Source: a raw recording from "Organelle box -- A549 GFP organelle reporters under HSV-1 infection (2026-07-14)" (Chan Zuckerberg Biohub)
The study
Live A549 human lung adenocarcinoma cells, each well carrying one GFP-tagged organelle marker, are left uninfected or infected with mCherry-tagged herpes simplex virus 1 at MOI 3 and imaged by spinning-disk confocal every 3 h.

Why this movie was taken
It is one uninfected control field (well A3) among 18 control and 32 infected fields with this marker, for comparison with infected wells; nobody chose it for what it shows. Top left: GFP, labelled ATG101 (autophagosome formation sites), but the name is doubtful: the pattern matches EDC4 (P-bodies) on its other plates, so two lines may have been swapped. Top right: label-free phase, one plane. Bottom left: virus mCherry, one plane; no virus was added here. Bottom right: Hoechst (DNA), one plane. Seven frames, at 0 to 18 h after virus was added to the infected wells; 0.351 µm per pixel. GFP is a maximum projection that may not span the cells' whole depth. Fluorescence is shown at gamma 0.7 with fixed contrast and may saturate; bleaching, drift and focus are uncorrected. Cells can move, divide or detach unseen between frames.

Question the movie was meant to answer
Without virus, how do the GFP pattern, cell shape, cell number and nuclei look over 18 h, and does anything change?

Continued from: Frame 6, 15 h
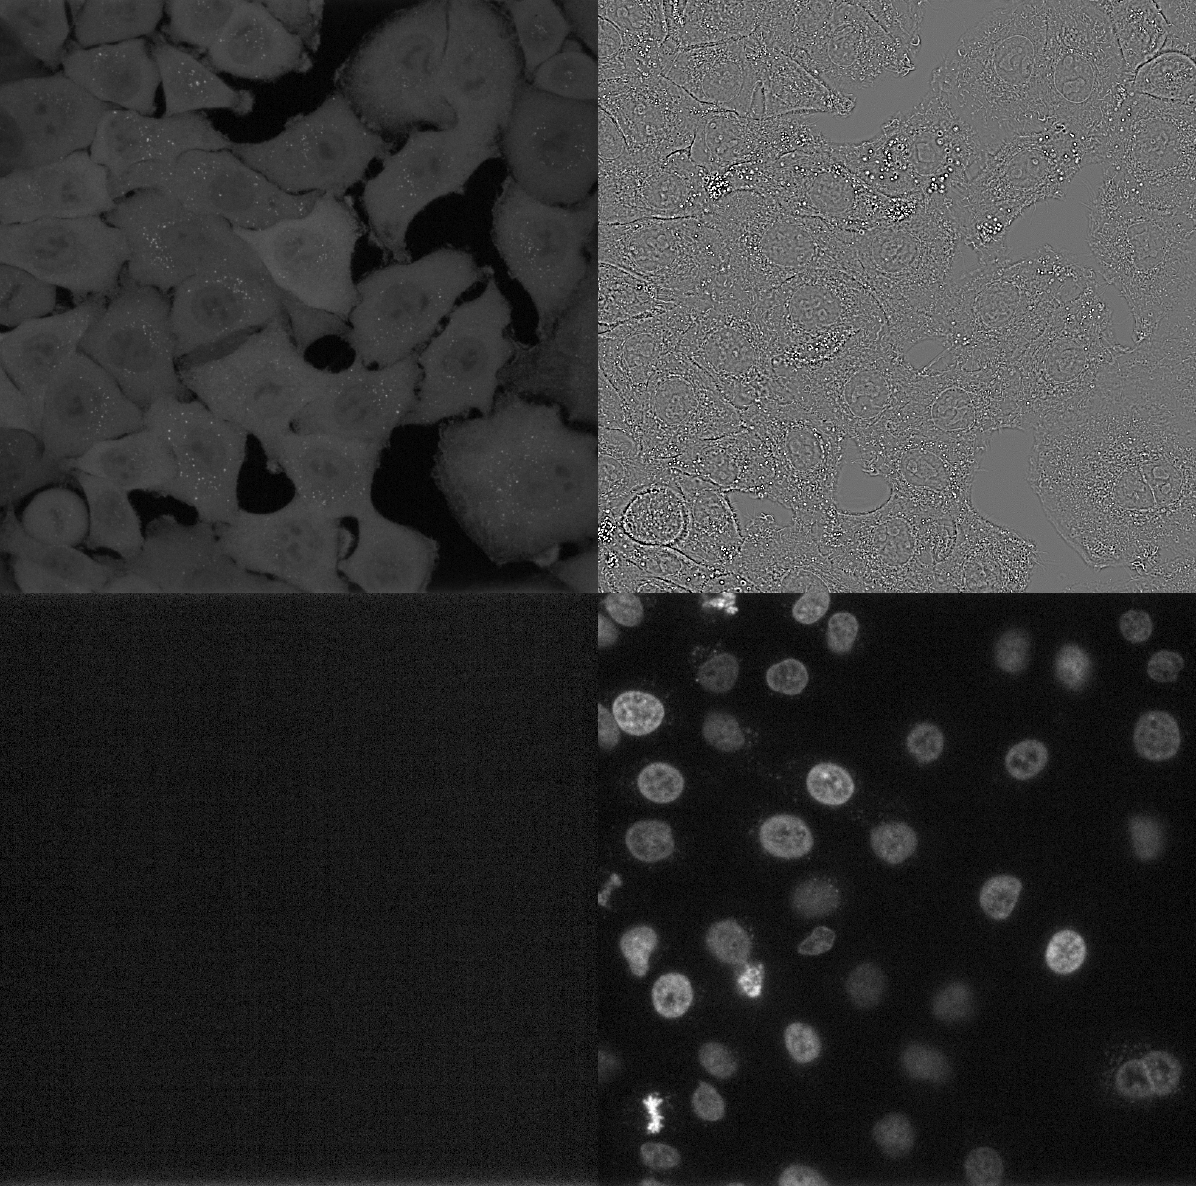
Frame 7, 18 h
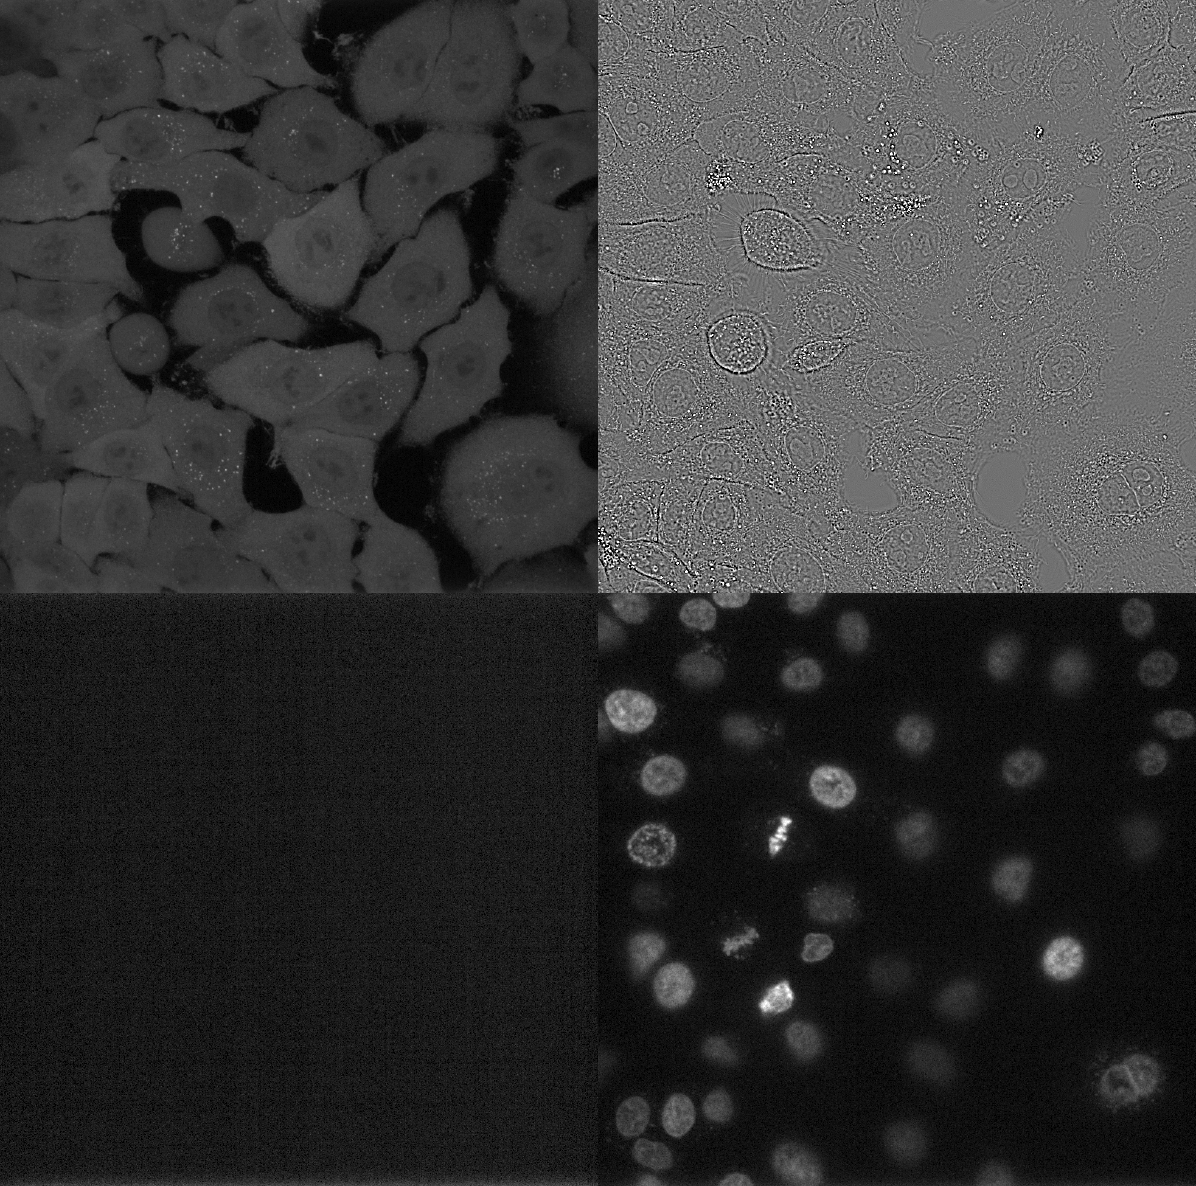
The uninfected culture is still proliferating. The 15 h metaphase cell in the lower-left island has divided into two adjoining flat cells with decondensed nuclei. The top-edge mitosis has probably also finished, and near the right edge two smaller nuclei replace one large one, so that cell probably divided unseen.

Two more island cells have rounded up around condensed chromosomes, exposing gaps where they had been spread. The upper one has a metaphase plate and radiating retraction fibres. The lower one still has chromosomes straggling off its plate, suggesting incomplete alignment. The upper cell keeps its cluster of bright puncta, about as many and as bright as at 15 h and now lying over the plate in projection. The lower cell shows fewer, about ten, but they are still distinct. Bright puncta therefore survive to metaphase in at least one cell, which argues against obligatory loss. A flat neighbour at the left has coarse, condensed chromatin, probably prophase.

The bright DNA body remains dense and is now larger, brighter and more uniform in the Hoechst plane, which fits condensed chromatin in a dying cell or its remnant, not progressive shrinkage. The binucleate cell remains undivided and punctate. Wider GFP gaps elsewhere may partly reflect thin edges missed by the projection. No virus signal appears, so mitosis and occasional death form this field's baseline.

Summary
These uninfected A549 cells formed a proliferating culture in which cells rounded for mitosis, stayed tied to the substrate by retraction fibres, then respread as daughters and closed open substrate. The isolated mitotic cell at 0 h had two nuclei by 3 h. Cells clearly rounded around condensed chromosomes at 3, 9 and 15 h were each replaced by two interphase nuclei in the next frame, so mitotic exit and respreading took under 3 h. At 18 h two more cells were mitotic and a neighbour was probably in prophase. The tagged protein stayed in a diffuse pool plus puncta that varied between cells, as expected if P-bodies or autophagosome formation sites respond to each cell's own state. Puncta nearly vanished in one mitotic cell (3 h) but stayed bright in others. Death was rare: one bright, clumped DNA body, probably the same dying cell's remnant, appeared from 9 to 18 h. A broad binucleate cell never divided.

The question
The movie answers partly. Cell shape and number changed through growth: cells spread from about 47% of the field at 0 h to about 87% at 15 h, and visible nuclei rose from roughly 40 to 50, edge nuclei included. Most nuclei stayed oval with textured chromatin, apart from mitotic figures in most frames, including a prophase and a just-divided pair at 12 h. The GFP pattern stayed diffuse and punctate. The diffuse pool dipped at 3 h and was back by 6 h, which rules out bleaching as the cause of the dip. Bright puncta were densest at 0 h, fell to about a quarter of that by 3 h and then stayed below the starting density. Two other control fields and one infected field showed the same early fall, so it is not a virus effect; handling, focus or bleaching of puncta could cause it. No virus signal appeared, whereas the infected field shows mCherry from about 9 h. One field at 3 h intervals gives no reliable death rate, and the pattern does not settle EDC4 versus ATG101.

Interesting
1. Some rounded cells kept bright puncta with condensed chromosomes (9 h, and a metaphase cell at 18 h with about as many as before), one nearly lost them (3 h), and one that began with few showed none bright (15 h). In other cells P-bodies disassemble before division [PMC3534667] and autophagosome initiation is repressed in mitosis [PMC7138195], so the survivors fit neither identity simply. Sure puncta persist; unsure why. Test with full-depth imaging every few minutes, plus DCP1A or endogenous EDC4 and ATG101 staining.

2. The blebbed cell near the upper edge (0 to 12 h) kept its GFP pool throughout and was apparently replaced by a flat, punctate cell by 15 h. Its faint nucleus at 3 and 6 h was probably out of the Hoechst plane. This is probably recovery from prolonged, non-lethal blebbing, perhaps after a faulty mitosis, though a neighbour could have moved in. Moderately sure. Test with frequent imaging, a caspase reporter and a membrane-integrity dye.

3. Hoechst specks surround the paired nuclei of the binucleate cell, clearest at 15 and 18 h, and lie beside some other nuclei from 0 h. They could be mitochondrial DNA, dye in lysosomes, engulfed DNA or mycoplasma. Sure of the specks, unsure of their identity. Test with TFAM, LAMP1 and anti-DNA staining, and mycoplasma PCR.

